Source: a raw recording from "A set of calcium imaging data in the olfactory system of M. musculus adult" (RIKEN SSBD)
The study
In vivo two-photon GCaMP imaging at several levels of the adult mouse olfactory system (sensory neurons, their axon terminals in glomeruli, mitral/tufted cells), comparing activity during nasal airflow and during odors at several dilutions.

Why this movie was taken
It is one trial of a concentration series with benzaldehyde and valeraldehyde. The mouse is alive and tracheotomized, with artificial sniffing at one cycle per 0.6 s (inferred). GCaMP3 reports calcium in mitral/tufted cells, probably their dendrites in glomeruli (inferred). Odor: benzaldehyde 1:100 (from the file label). Stimulus times were not recorded; onset near 55 s is inferred from sampled trials of the series, and the end is unknown. Both panels show the same 509 x 24 µm strip, 0.66 µm per pixel. Top: fluorescence in gray, lightly smoothed. Bottom: dF/F against the mean of 48-53 s, blurred by 4 µm: black no change, red +30%, yellow +80%, white +150% or more, blue -25%, cyan -50%. 207 frames, 0.106 s apart, each the mean of 3 scans, cover 48.0-69.8 s of a 73 s recording. There are about six frames per sniff cycle. Motion and bleaching are uncorrected and detector offset is not subtracted, so dF/F sizes are approximate.

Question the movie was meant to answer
Does fluorescence along the strip change around the odor period, where and when, and is any change related to the sniff cycle?

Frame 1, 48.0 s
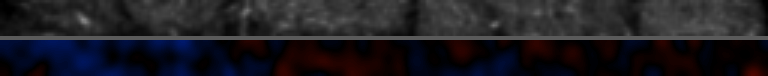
Mitral and tufted cells, the output neurons of the olfactory bulb, carry the GCaMP3 here. Each typically sends one apical dendrite into a single glomerulus, where it branches into a tuft and receives glutamate from the axons of sensory neurons that share one odorant receptor. Local periglomerular and short-axon cells shape that input, and granule cells inhibit the lateral dendrites deeper down. The strip probably crosses several glomeruli: finely textured neuropil is divided into domains roughly 100 µm or more wide by dark gaps, which could be glomerular borders, unlabelled cells or vessels. A few brighter spots may be dendrite segments or small somata.

Because the trachea is cut, a pump draws air through the nose, so sniff timing is independent of the animal's breathing. In other work, airflow alone can drive sensory neurons mechanically and pace these cells. The trial asks what benzaldehyde adds to that rhythm, and in which glomeruli.

The cells are now at baseline, several seconds before the presumed odor. Calcium lies slightly below its mean in the domains at one end and slightly above it in a middle domain. These weak differences could reflect sniff phase, spontaneous firing, noise or tissue motion; one frame cannot separate them.

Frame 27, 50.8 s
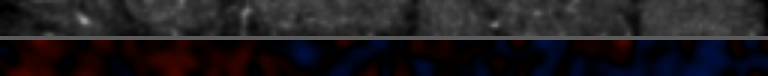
The mitral and tufted cells at one end of the strip are already paced at the period of the artificial sniff, before any odor is expected. Calcium in these domains swings about 5-6% either side of its mean once per 0.6 s cycle, with peaks near 48.2, 48.8, 49.5, 50.0 and 50.6 s. The glomerular domain at the opposite end swings by only about 1%, and it peaks close to the first end's lows, as if in a different sniff phase.

In other work, air movement without odor drives sensory neurons, at least partly through mechanosensation, and tufted and mitral cells lock to it at different times [PMC7378796]. GCaMP3's slow decay would blunt such a rhythm, fitting the small swings. Pump-driven tissue movement could mimic it. The tissue shifts sideways by less than about 0.1 µm with each sniff, which makes that less likely, but a slight change in focal depth remains possible. The earlier baseline difference was therefore probably a low point of this rhythm rather than noise.

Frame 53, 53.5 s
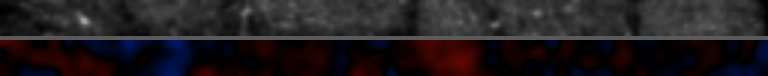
The mitral and tufted cells are still at baseline, and the sniff rhythm at the first end continues without a missed cycle. Calcium there peaks near 51.2, 51.9, 52.5 and 53.0 s and is climbing again at 53.5 s, at the same phase as before. The swings shrink a little around 52.3 s and then recover, so airflow drive probably varies slightly from cycle to cycle while keeping its timing. The rhythm extends through the whole domain around the bright spot, strongest near it, which fits many dendrites being driven together better than one cell firing.

From 53.3 s, neuropil beside the central dark gap also rises, to about +11% on average at 53.4 s and still about +8% at 53.5 s, with a sharp edge at that gap, while a domain near the first end dips. Such confinement would suit tufts sharing one glomerulus's input. The preceding cycles show no comparable rise there, so a spontaneous burst is more likely than a sniff-locked one. This small event, before the presumed onset, does not establish an odor response.

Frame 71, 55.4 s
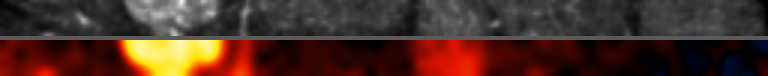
The odor has probably arrived: mitral and tufted cells of one glomerulus near the first end go from baseline at 55.1 s to roughly double their resting calcium at 55.4 s, about half a sniff cycle. Benzaldehyde probably binds the receptor shared by that glomerulus's sensory neurons, whose glutamate depolarizes the tufts together, with calcium entering through glutamate receptors and voltage-gated channels. The rounded, roughly 65 µm patch brightens in place with sharp edges, so tissue motion is unlikely. It also shows that the broad domains drawn at rest were not all single glomeruli.

A thin process beside it and the neuropil next to the central gap rise by perhaps 30-40%. That neuropil's rise near 53.4 s had faded to within a few percent of baseline by 54.1 s, so the earlier event was probably separate from this response. The far end barely changes, suggesting weak benzaldehyde input there.

Until now the first end has kept its 0.6 s rhythm, with peaks near 53.6, 54.3 and 54.9 s. The glomerulus starts to rise at about 55.2 s, within a single sniff cycle of the last of these.

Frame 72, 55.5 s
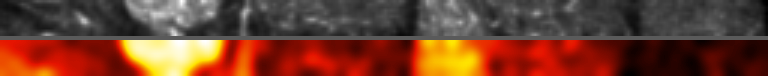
A second glomerulus has now joined: the mitral and tufted tufts beside the central gap go from about +35% to roughly +70-80% within one 0.1 s frame, while the first glomerulus climbs further, past about +100%. Benzaldehyde at 1:100 probably binds several receptors. The second group may lag because its sensory neurons have lower affinity, receive odor later or fire more slowly, though a weaker response crossing the same level later would look alike.

The second patch, about 45 µm wide, ends sharply at the gap and, on its other side, against a domain rising only about 20-30%, so two glomeruli seem to abut there without a dark border. The first end rises too.

The broad, weaker rise could be modest odor input, airflow drive in this sniff, or spread through local circuits. Out-of-focus light or a slight focus shift could add to it, but bright spots strengthen largely in place. The far end only returns to about baseline, arguing against a uniform artefact.

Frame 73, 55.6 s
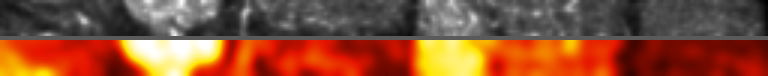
The odor response is still building, and a third domain has joined it: mitral and tufted tufts beyond the second glomerulus go from about +20-30% to roughly +40-50% in 0.1 s, with small foci higher. This domain spans about 90 µm and its rise stops abruptly at the next dark gap. That favors input to its own glomerulus over out-of-focus light or diffuse spread, and the foci may be individual dendrite branches.

The second glomerulus reaches about +100% and the first approaches the top of the scale, while the first end also climbs. Counting from the first glomerulus's start at about 55.2 s, recruitment has taken some 0.3-0.4 s. That still fits within one sniff cycle, and probably reflects sensory neurons with different benzaldehyde sensitivities responding to the same inhalation. Weaker glomeruli may fire later, or simply accumulate detectable calcium more slowly.

The far end now rises by perhaps 15%, so its cells may receive weak drive too, although a slight focus shift could produce a change that small.

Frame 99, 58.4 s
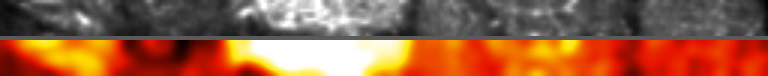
Benzaldehyde now drives the mitral and tufted cells of different glomeruli on different time courses, and most domains burst with each sniff. Between the first glomerulus and the central gap, a domain about 115 µm wide goes from roughly +30% at 55.7 s to about +150% at 56.1 s, and then peaks every 0.6 s through 58.4 s. The last to start strongly is thus the most persistent, weakening the earlier idea that lag simply means weaker input.

The first glomerulus peaks near 55.8 s, then falls to about +20% by 58.4 s, halving in roughly 0.5-0.7 s. GCaMP3 releases calcium faster in vitro at 37 °C, with a half-time of 0.13 s [PMC4630588], so its cells probably wind down over several sniffs. Because its neighbor stays active, odor offset is an unlikely cause; adaptation or depolarization block of strongly driven sensory neurons, or inhibition by local interneurons, fits better. The second glomerulus follows about 0.9 s later, to about +45%. At 1:300 and 1:900 it stays high, so its collapse probably needs strong drive.

The third domain peaks near 57.4 s. The far end, first raised at 55.6 s, gains with each sniff to about +50% by 57.4 s, suggesting slow build-up of low-affinity input. Both peak about 0.17 s after the persistent glomerulus in each cycle.

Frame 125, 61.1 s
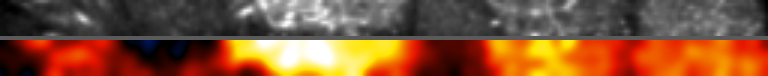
Benzaldehyde now holds mitral and tufted cells in separate states: some glomeruli fall nearly silent, others burst with every sniff. The second glomerulus halves to about +22% by 59.3 s and levels off near +11% by 60.3 s. The first settles near +10% overall, with only small patches a few percent below baseline and almost no sniff ripple. Its output cells therefore barely respond to each inhalation, but the patches are too slight to separate inhibition from sensory adaptation or a small tissue shift.

The persistent glomerulus keeps a core near or above +150% at each peak, so its sensory neurons still deliver input and the odor is probably still present. Its core and the first end peak together near 58.5, 59.0, 59.7, 60.3 and 60.9 s. The third domain and far end peak about 0.16 s later in every cycle, and the change of phase falls sharply at the central gap. That establishes sniff locking with domain-specific timing and argues against uniform motion. In other work, output cells vary in inhalation-linked latency more than their sensory input can explain [PMC6597857], so local circuits may add to this lag.

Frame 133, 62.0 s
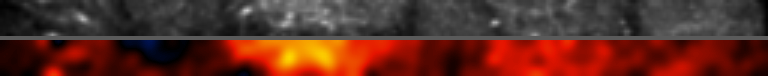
Odor drive is probably ending: mitral and tufted cells in every active glomerulus lose calcium together, whatever their earlier time course. The persistent glomerulus had its last full burst near 60.9 s. At the next due peak, near 61.5 s, its calcium only slows in its fall, and its core then drops to about +55% on average by 62.0 s, its flank faster. The third domain falls from about +55% to +25% and the far end from +45% to +15%, both most steeply after about 61.6 s.

Such a shared decline suggests loss of a common input, most simply benzaldehyde leaving the nose, unlike the first glomerulus's solitary fall. A decay lasting many tenths of a second fits GCaMP3's slow kinetics plus residual firing. Bleaching is too slow, and dendrites fade in place, arguing against a large shift.

The sniff rhythm itself persists: the first end rises at 61.4 s and the third domain holds up on time at 61.5-61.6 s, so a pump pause is unlikely. The persistent core pauses in its fall at 61.7-61.8 s, midway between its earlier peak times, which hints that its sniff phase is moving. The first glomerulus stays within a few percent of baseline and does not rebound.

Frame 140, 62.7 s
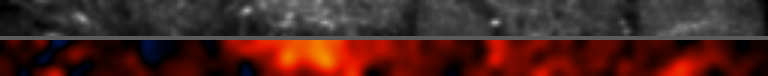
The mitral and tufted cells of the persistent glomerulus fire one more burst on a falling background, now about half a sniff cycle away from their timing during odor. Their brightest tufts drop to about +60% by 62.2 s, jump to about +100% at 62.3-62.4 s, and return to about +55% by 62.7 s. The peak falls two and a half 0.6 s cycles after the last full burst at 60.9 s, and one cycle after the pause at 61.8 s.

So the shared decline at 62.0 s did not mark a complete loss of drive: residual benzaldehyde, or airflow, may still excite this glomerulus later in the sniff. In other work, mitral cells answer odor partly by advancing their phase, perhaps by overcoming the inhibition they receive without odor [PMC7378796], so losing odor could set them back. Rebound after inhibition is another possibility. The third domain rebounds weakly at the same time, from about +20% to +27%, then fades to about +15%, while the far end keeps about +11%.

The first end dips below baseline at 62.3 s and peaks at 62.5-62.6 s, exactly on its old schedule. It now opposes the burst because the persistent glomerulus has shifted, so lateral inhibition is not needed to explain it.

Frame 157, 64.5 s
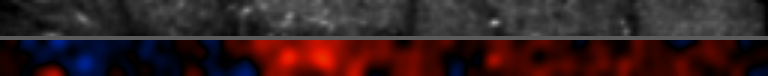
The mitral and tufted cells of the persistent glomerulus keep bursting once per sniff while their odor drive fades, so the 62.4 s burst was not the last. Calcium in their brightest tufts peaks at 62.9-63.0 s (about +100%), 63.6 s (about +80%) and 64.2 s (about +70%), with intervening lows sinking to about +30%. These peaks continue the 0.6 s rhythm from 62.4 s at its new phase. The flank rises and falls with the core but stops at the central gap, arguing against pump-driven motion. Probably each sniff still delivers residual benzaldehyde, or airflow excites sensitized sensory neurons, and GCaMP3 decays partly between bursts.

The third domain also alternates weakly, between about +11% and +17%, nearly in step with the core instead of lagging it as during odor. The far end fades to about +5-10% with smaller swings, suggesting weaker residual input.

Cells at the first end average a few percent below baseline, and 5-15% below around their bright spot, yet they still peak once per sniff on their old schedule, opposite to the core. The tissue now sits nearly 1 µm from where it began, so a lasting shift could explain the lowered level as well as inhibition could.

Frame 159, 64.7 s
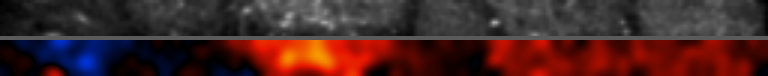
The mitral and tufted cells of the persistent glomerulus are starting another sniff-timed burst. Their brightest tufts climb from about +30% at 64.5 s to nearly +60% at 64.7 s, and the flank rises with them as far as the central gap. The next peak in the 0.6 s rhythm was due near 64.8 s, so this rise comes on time, though it may not have peaked yet. The 0.2 s climb probably combines spread-out sensory firing during one sniff with GCaMP3's slow rise.

The third domain and far end also rise, from about +5-10% to +15%, the far end a little ahead of the core. They continue the weak alternation of earlier cycles, so these cells probably still receive some sniff-timed drive, without the lag they had during odor.

Between them, the second glomerulus stays near baseline, so its cells remain unresponsive while both neighbors are excited. The first end falls by about 5% over the same frames, as its own phase predicts. This selectivity argues against uniform motion or scattered light, and favors glomerulus-specific input or inhibition.

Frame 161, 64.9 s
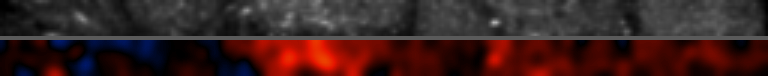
The sniff-timed burst in the persistent glomerulus is already over: calcium in its mitral and tufted cells peaked near 64.7 s at about +60%, eased slightly by 64.8 s and reached roughly +40% by 64.9 s, with the flank falling too. This peak is lower than the one at 64.2 s, so each sniff probably still excites these cells, but with less residual benzaldehyde. The fall over about 0.2 s is probably GCaMP3 decay after firing slows.

The third domain and far end slip together from about +15% to +10%, completing a small rise and fall with the core, as in the cycles before. That supports weak sniff-timed drive there.

Cells at the first end do the opposite, recovering from about 5% below baseline on average, and more around their bright spot, to near it. This is the same alternation, with the same timing and a similar size, that they showed before odor. They are therefore probably still driven by airflow at their own sniff phase, although a change in focal depth with each sniff cannot be excluded.

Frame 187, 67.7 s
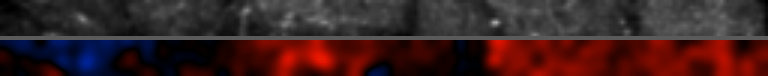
The persistent glomerulus keeps bursting with every sniff, ever more weakly, probably as residual benzaldehyde clears. Its brightest mitral and tufted tufts reach about +50% at 65.4 and 65.9 s, +40% near 66.5 s, a little over +30% at 67.1 s and just under +30% at 67.7 s. The lows between sink as well, so each sniff adds a smaller calcium rise to a falling background. No expected burst is missing, which points to slowly waning input rather than a sudden loss.

The third domain and far end alternate at the same period, between about +10-17% and +5-15%, with the far end slightly ahead of the core. Their swings do not shrink as the core's do, so airflow may drive them more than leftover odor does.

The first end peaks near 66.1 and 67.4 s, on its old schedule and opposite to its neighbors. Its bright spot dims at each low, but it did so before odor too. The tissue moves sideways by less than 0.1 µm with the sniff, so this alternation more likely continues the earlier airflow rhythm than reflects tissue shift, although focal depth remains unmeasured.

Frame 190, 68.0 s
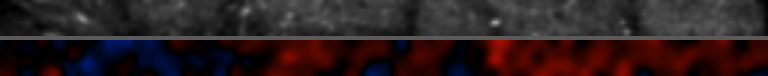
The mitral and tufted cells of the persistent glomerulus still get a faint push from each sniff and are now between pushes. Calcium in their brightest tufts eases from about +30% at 67.7 s, five 0.6 s cycles after the 64.7 s peak, to roughly +10-15% at 68.0 s, half a cycle later. The fall is steady, as expected if firing stops briefly and GCaMP3 decays.

The third domain and far end also fall, from about +15% to +7-10%, with the third domain holding through 67.8 s before dropping. Such a shared rhythm, now similar in size across domains, could be airflow drive rather than residual benzaldehyde. The second glomerulus barely changes.

The first end recovers to about baseline by 67.9 s, again opposite to the others and on the schedule it has kept since before odor, while slight dips persist beside it. Airflow drive at a different sniff phase fits this without requiring inhibition by its neighbors.

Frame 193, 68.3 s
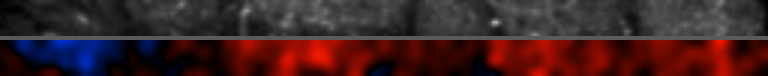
The mitral and tufted cells of the persistent glomerulus answer another sniff, now only weakly. Calcium in their core stays near +10% through 68.1 s, then climbs to about +30% in its brightest tufts by 68.3 s, six 0.6 s cycles after the 64.7 s peak. The flank rises with it up to the central gap. Sniff-timed drive therefore continues, carried by airflow or traces of benzaldehyde.

The third domain and far end rise from about +7-10% to +15-18%, mostly by 68.2 s, about one frame ahead of the core. During the odor they lagged it by about 0.16 s, so their relative timing may depend on whether odor or airflow drives them. The second glomerulus stays near baseline.

Cells at the first end fall to about 5% below baseline on average, and about 15% around their bright spot, starting by 68.1 s. Because this precedes the core's rise, inhibition triggered by that burst is unlikely. It is the usual low of their own sniff rhythm, which has kept its timing since before odor.

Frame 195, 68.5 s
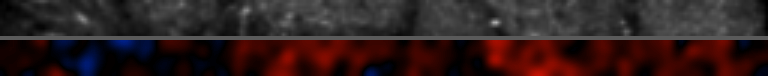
The weak burst of the persistent glomerulus is over: calcium in its brightest mitral and tufted tufts eases from about +30% at 68.3 s to +20% at 68.4 s and about +15% at 68.5 s, as expected just before the next trough. The flank drops first, while two small foci in the core linger, perhaps dendrite branches that were driven harder.

The core halves in about 0.2 s, faster than the first glomerulus fell after its odor peak. That slower fall probably included continued firing, whereas here firing may simply pause between sniffs. In other work, GCaMP3 releases calcium with a half-time of about 0.13 s at body temperature [PMC4630588], so indicator decay alone can account for this drop. The first end recovers over the same two frames, on its own sniff phase, though dips persist around its bright spot.

The far end also falls, to about +7%, but the third domain keeps slightly more, about +11%, highest near the second glomerulus. That unevenness argues against a purely uniform shift and leaves room for weak airflow-driven firing.

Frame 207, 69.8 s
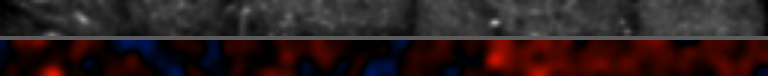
The mitral and tufted cells have nearly lost their benzaldehyde response, leaving a small rhythm at the sniff period. Calcium in the brightest tufts of the persistent glomerulus rises to about +20% at 69.0 s and again near 69.6 s, and the core average falls to roughly +5% by 69.8 s. The far end is highest near 68.8 and 69.5 s, with the third domain rising alongside it, and they ease to about +7% and +11%.

The far end leads the core by about 0.1 s over these cycles. A single tissue shift should move all domains together, so this lead favors airflow reaching their sensory neurons, or recruiting their output cells, at different phases.

The first end dips when the others rise and recovers at 69.2 and 69.8 s, at almost the same sniff phase and size as before odor. It has therefore kept one schedule throughout, and the others now alternate with it. The lingering elevation of the third domain and far end also follows weaker benzaldehyde trials of this series but not the weakest valeraldehyde one, so residual odor drive is more likely than slow drift alone.

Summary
Mitral and tufted cells gather sensory input through tufts in single glomeruli, where local interneurons shape their firing. At 48.0-55.1 s the first end already swung about 6% with every 0.6 s sniff, while other domains were nearly still. Odor drive probably began near 55.2 s: one glomerulus doubled its calcium by 55.4 s, and the glomerulus beside the central gap reached about +70% by 55.5 s. A third domain joined by 55.6 s, and the far end rose weakly.

Responses then diverged. The first glomerulus fell toward baseline from 56.6 s and the second by about 59-61 s, while a domain between them exceeded +150% and persisted. The far end built up sniff by sniff to about +50% by 57.4 s. This probably reflects different receptor affinities, adaptation and inhibition.

A shared decline from about 61.2 to 62.0 s suggests waning odor. The persistent glomerulus kept bursting once per sniff, about half a cycle away from its odor-period timing and ever more weakly, until its core was only about 5% above baseline at 69.8 s. The third domain and far end remained about 7-11% raised.

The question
The movie largely answers this. Fluorescence clearly changes around the presumed odor period, and differently along the strip: 55.2-55.6 s show staggered onset, 58.4 s shows divergence, and 61.2-62.0 s show shared decline. Sharp borders and opposing changes make uniform motion or bleaching unlikely causes of the large responses.

Sniff locking is strong. The first end follows the 0.6 s cycle at nearly one phase before, during and after odor. During odor the persistent glomerulus peaks with it, and the third domain and far end about 0.16 s later. After odor the persistent glomerulus peaks about 0.3 s later in the cycle. The collapsed glomeruli show little rhythm. Sideways tissue motion with the sniff is below 0.1 µm, but focal depth is unmeasured, so the small pre-odor and late swings could include some motion. Without recorded valve and pump times, or an air-only trial, this trial cannot establish odor onset, offset or true sniff phase.

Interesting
First, the earliest glomerulus nearly falls silent while its neighbor stays strongly active. In other trials of this series the second glomerulus stays high at 1:300 and 1:900, and the first keeps bursting with the sniff at 1:8100 valeraldehyde. Collapse thus seems to need strong drive, favoring sensory adaptation, depolarization block or strongly recruited inhibition. Imaging sensory terminals and output tufts together, with local GABA receptor block, would separate these.

Second, the persistent glomerulus changes sniff phase by about half a cycle when odor wanes, while the first end does not. Other work finds that mitral cells answer odor partly by phase advance, whereas tufted cells change rate [PMC7378796], so the two domains may be dominated by different cell types or balances of inhibition. The shift is clear and recurs at 1:300 and 1:900; my confidence in that cause is low. Cell-type-specific imaging locked to the pump, with air-only trials, would test it.

Third, the far end lags the persistent core by 0.16 s during odor but leads it by about 0.1 s at the end, mostly because the core's timing moved more. Timing may depend on whether odor or airflow dominates. My confidence is moderate, because late swings are small. Faster imaging, varied sniff rates and a calcium-insensitive reference dye would test it.

